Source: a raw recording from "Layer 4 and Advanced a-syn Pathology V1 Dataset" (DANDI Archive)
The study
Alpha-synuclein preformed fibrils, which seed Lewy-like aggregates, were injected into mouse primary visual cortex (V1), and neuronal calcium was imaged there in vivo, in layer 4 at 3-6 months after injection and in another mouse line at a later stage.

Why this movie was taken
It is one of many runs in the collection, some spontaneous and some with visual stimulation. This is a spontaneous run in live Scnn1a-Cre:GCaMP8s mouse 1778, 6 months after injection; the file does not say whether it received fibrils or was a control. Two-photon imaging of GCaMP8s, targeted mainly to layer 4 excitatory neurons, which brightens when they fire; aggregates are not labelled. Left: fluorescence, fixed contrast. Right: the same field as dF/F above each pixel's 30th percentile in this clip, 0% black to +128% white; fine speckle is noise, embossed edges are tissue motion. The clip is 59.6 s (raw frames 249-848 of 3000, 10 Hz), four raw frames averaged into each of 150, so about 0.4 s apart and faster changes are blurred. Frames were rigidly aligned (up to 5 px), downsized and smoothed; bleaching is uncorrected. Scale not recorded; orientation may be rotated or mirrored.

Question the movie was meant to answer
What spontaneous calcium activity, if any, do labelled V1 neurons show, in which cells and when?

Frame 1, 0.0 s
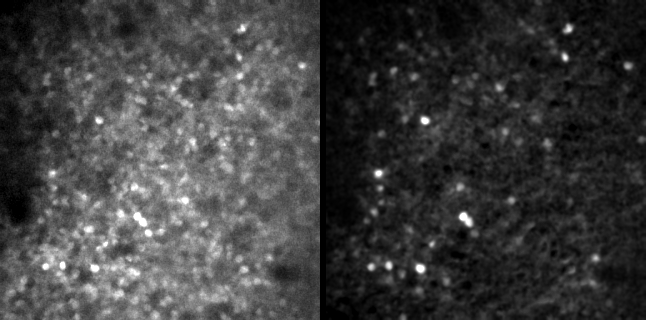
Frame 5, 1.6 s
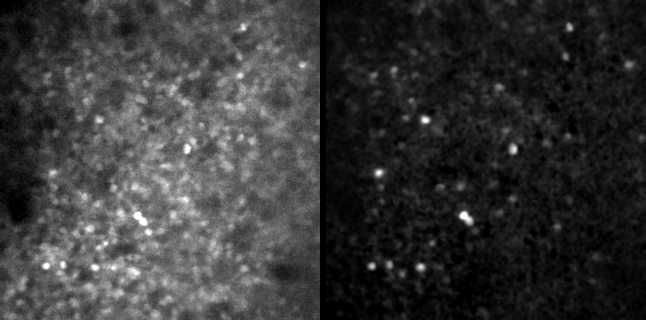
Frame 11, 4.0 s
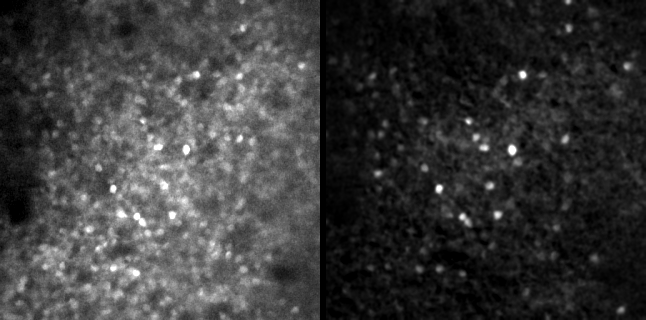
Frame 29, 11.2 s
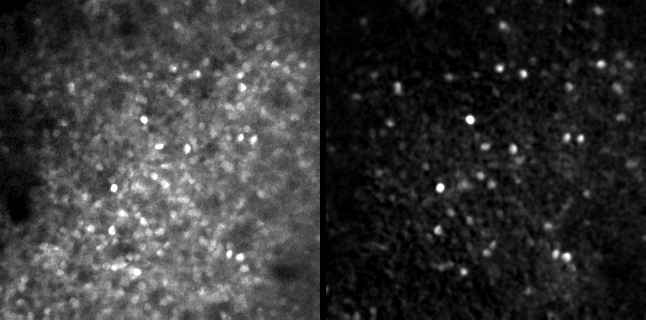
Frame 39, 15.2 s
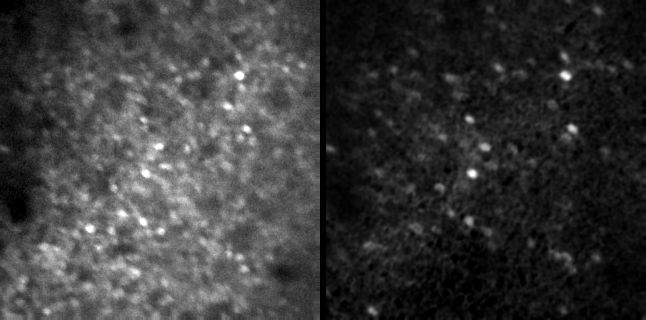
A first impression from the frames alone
Two groups of neurons seem to take turns: A, B, A, B, within 35 s. Seen: the left-edge cell by the dark vessel-like area, an upper-left cell and the top upper-right cells are active at 0-1.6 s. They are active again at the same positions around 18-23 s. In between (about 3-16 s) and afterwards (27.6-34.8 s) a largely different mid-field/right group dominates, again at matching positions. The notes report recurrence of each group but not their alternation. Known: cortical ensembles recur spontaneously. Inference: mutual suppression through shared inhibition, or two thalamic or retinotopic input pools alternating over about 10-20 s, could produce this. There are only two cycles, and matching was partly by eye, so chance ordering is possible.

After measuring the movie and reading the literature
Two recurring cell groups, but no proven turn-taking
In one minute of unstimulated activity in a mouse's visual cortex, one set of neurons clearly came on twice and another partly did, in the order A, B, A, B, but two visits each cannot show turn-taking, and the pattern did not continue later or in a second run of the same tissue.

The tests that decide this finding come out against it. After 36 s the two groups show no antagonism (r +0.05). ABAB scores do not beat nulls that keep ensembles but randomise their timing, in this movie or in any of the five others (0 of 5). Regressing out residual tissue displacement weakens the recurrence, and displacement explains more activity than time-shifted copies of itself.

What is seen is recurrence, in one clip. The population pattern at 3-16 s returns at 28-35 s (similarity 0.39), and the pattern at 0-1.6 s returns at about 21-24 s (0.50), while cross-pairs stay low. With groups chosen on the first cycle, B's return is clear: 20 of 28 B cells against one of 24 A cells, or 18 of 25 against 28 of 110 other responsive cells after removing near-duplicates (p 2.8e-5). A's return is partial: 9 of 24 cells, and 9 of 22 against 22 of 110 in the strict test (p 0.052). The groups are intermixed across the field. The left-edge feature at 18.8-20.4 s is two neighbouring bodies, the original soma firing again only near 22 s. Both groups are active together at 2.4-8.4 s.

The order carries little information. Two states visited twice each must alternate, and with two other states mixed in 71% of orders still do. Other cells dominate after 39 s. In an overlapping second run of the same mouse, tracked A and B cells correlate positively (+0.30), but only 1 of 13 A and 6 of 10 B cells were active.

Cause is untested. Mutual suppression fits poorly: A returns after B has faded, and about 3 s of quiet separates A2 from B2. Shared input such as gaze, arousal or movement would suit the clustered onsets, and head-fixed mice make about three saccades a minute to which V1 responds on a grey screen, but nothing of this was recorded. Focus change stays possible as a contributor: quiet bright cells barely change and anatomy stays at r 0.94-0.98, yet there is no z-stack and alignment hides the original motion.

The excerpt matters too. It begins with A already high, so what came before is unknown, and slow decline accounts for part of the negative correlation (-0.69, or -0.36 detrended).

Recurring spontaneous ensembles with partial membership are published for mouse visual cortex (PMC8376248). The record reports no such analysis. Fibril status is unknown, so nothing here bears on pathology.

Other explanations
1. Active mutual suppression through shared inhibition, about 5%. For: r(A,B) -0.69 (detrended -0.36) at 18-36 s; 0 shared cells in A2 and B2. Against: co-activity at 2.4-8.4 s, A2 starting after B has decayed, a silent gap of about 3 s before B2, no antagonism after 36 s or in the second run. Inhibition was not recorded.
2. Two input pools alternating every 10-20 s, about 10%. Shared input is plausible; a two-pool rhythm is not shown, with two visits each and other groups later.
3. Focus or tissue displacement creating or shaping the recurrence, about 15% as main cause and likelier as a contributor. For: displacement covariates beat time-shifted copies (p < 0.01); regressing 4 of them takes A1-A2 similarity to 0.30 (shifted copies 0.44, p 0.08) and B1-B2 to -0.01 (shifted 0.17, p 0.10), and 10 take both below zero (A p < 0.01, B p 0.06); similarity outside detected cells tracks activity similarity (r 0.63) and sharpness steps up near 25 s. The shift estimates can themselves be pulled by bright cells, and movement can drive both. Against: displacement distance does not predict activity similarity (r -0.09), segment anatomy stays at r 0.94-0.98, sharpness alone is unrelated (p 0.33), the first switch has no sharpness change (0.837 vs 0.856), 92 quiet bright cells change by 2-5% of baseline. No z-stack, so it stays open.
4. Fibril pathology: untestable, injection unknown.
5. Noise: excluded for B's return; A's return is marginal in the strictest test (p 0.052).

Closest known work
Nearest: PMC8376248 (opened). Ensembles in spontaneous activity of awake mouse visual cortex recur within and across sessions, with only 42% of active cells shared between runs 5 min apart, and cells positively or negatively correlated with locomotion. Same: recurring groups, partial membership, low carry-over between runs. Differs: layer 2/3, no fibril study; the passages read say nothing of alternation. Left as new here: only an ABAB order in 36 s of one clip, which chance ordering explains.
PMC9534749 (opened): mouse V1 saccade responses, about 3.1 saccades per minute, present on a grey screen; brief responses, not plateaus of several seconds.
PMC5030095 (opened): locomotion responses of layer 4 excitatory cells in V1, dependent on light or dark; no alternation in the passages read.
PMC10620084 (opened): movement-linked activity in macaque visual cortex mostly explained by retinal input.
PMC5095518 (opened): V1 model with competing groups through inhibition, fast and non-persistent.
PMC8643497 (opened): fibril-seeded S1, more spontaneous activity and more correlation during whisking; no alternation in the passages read.
PMC11015011 (not opened; abstract only): activated and inactivated ensembles during visual stimulation.

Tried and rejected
Tests the claim needs: held-out groups (run: B passes, A marginal); negative A-B correlation beyond the first two cycles (run: fails); order beyond chance (run: fails); same cells in a second run (run: no antagonism, weak power); displacement regressed out (run: came out against the recurrence, though ambiguous). Could not be run: all 3000 raw frames, eye and running traces, z-stack.
Cell-wise circular-shift null for ABAB gave p 0.00 in the main movie and in two others; rejected because it destroys co-firing. PC components can flip sign, so NMF was added; its most favourable result is p 0.07 (main, 8 components). Applied frame shifts estimated from edge fill show no relation to A or B (p 0.55-0.98), but the estimate is crude and was not validated, so I give it no weight. The grating run of the same mouse could not be registered (best r 0.28). A check failed and was redone in a check. A check used slightly different windows for A and B; corrected in a check.
Processing: the clip is a 60 s excerpt cut inside a run, so A1 is already high at frame 1 and its onset and any earlier order are unseen; the excerpt itself could make a two-cycle pattern look complete. Averaging four frames blurs onsets below 0.4 s but cannot create states lasting many seconds. Rigid alignment (up to 5 px) hides the original motion and any focus change that came with it. The dF/F panel was not used for the traces. Uncorrected decline contributes to r(A,B): -0.69 becomes -0.36 when detrended.

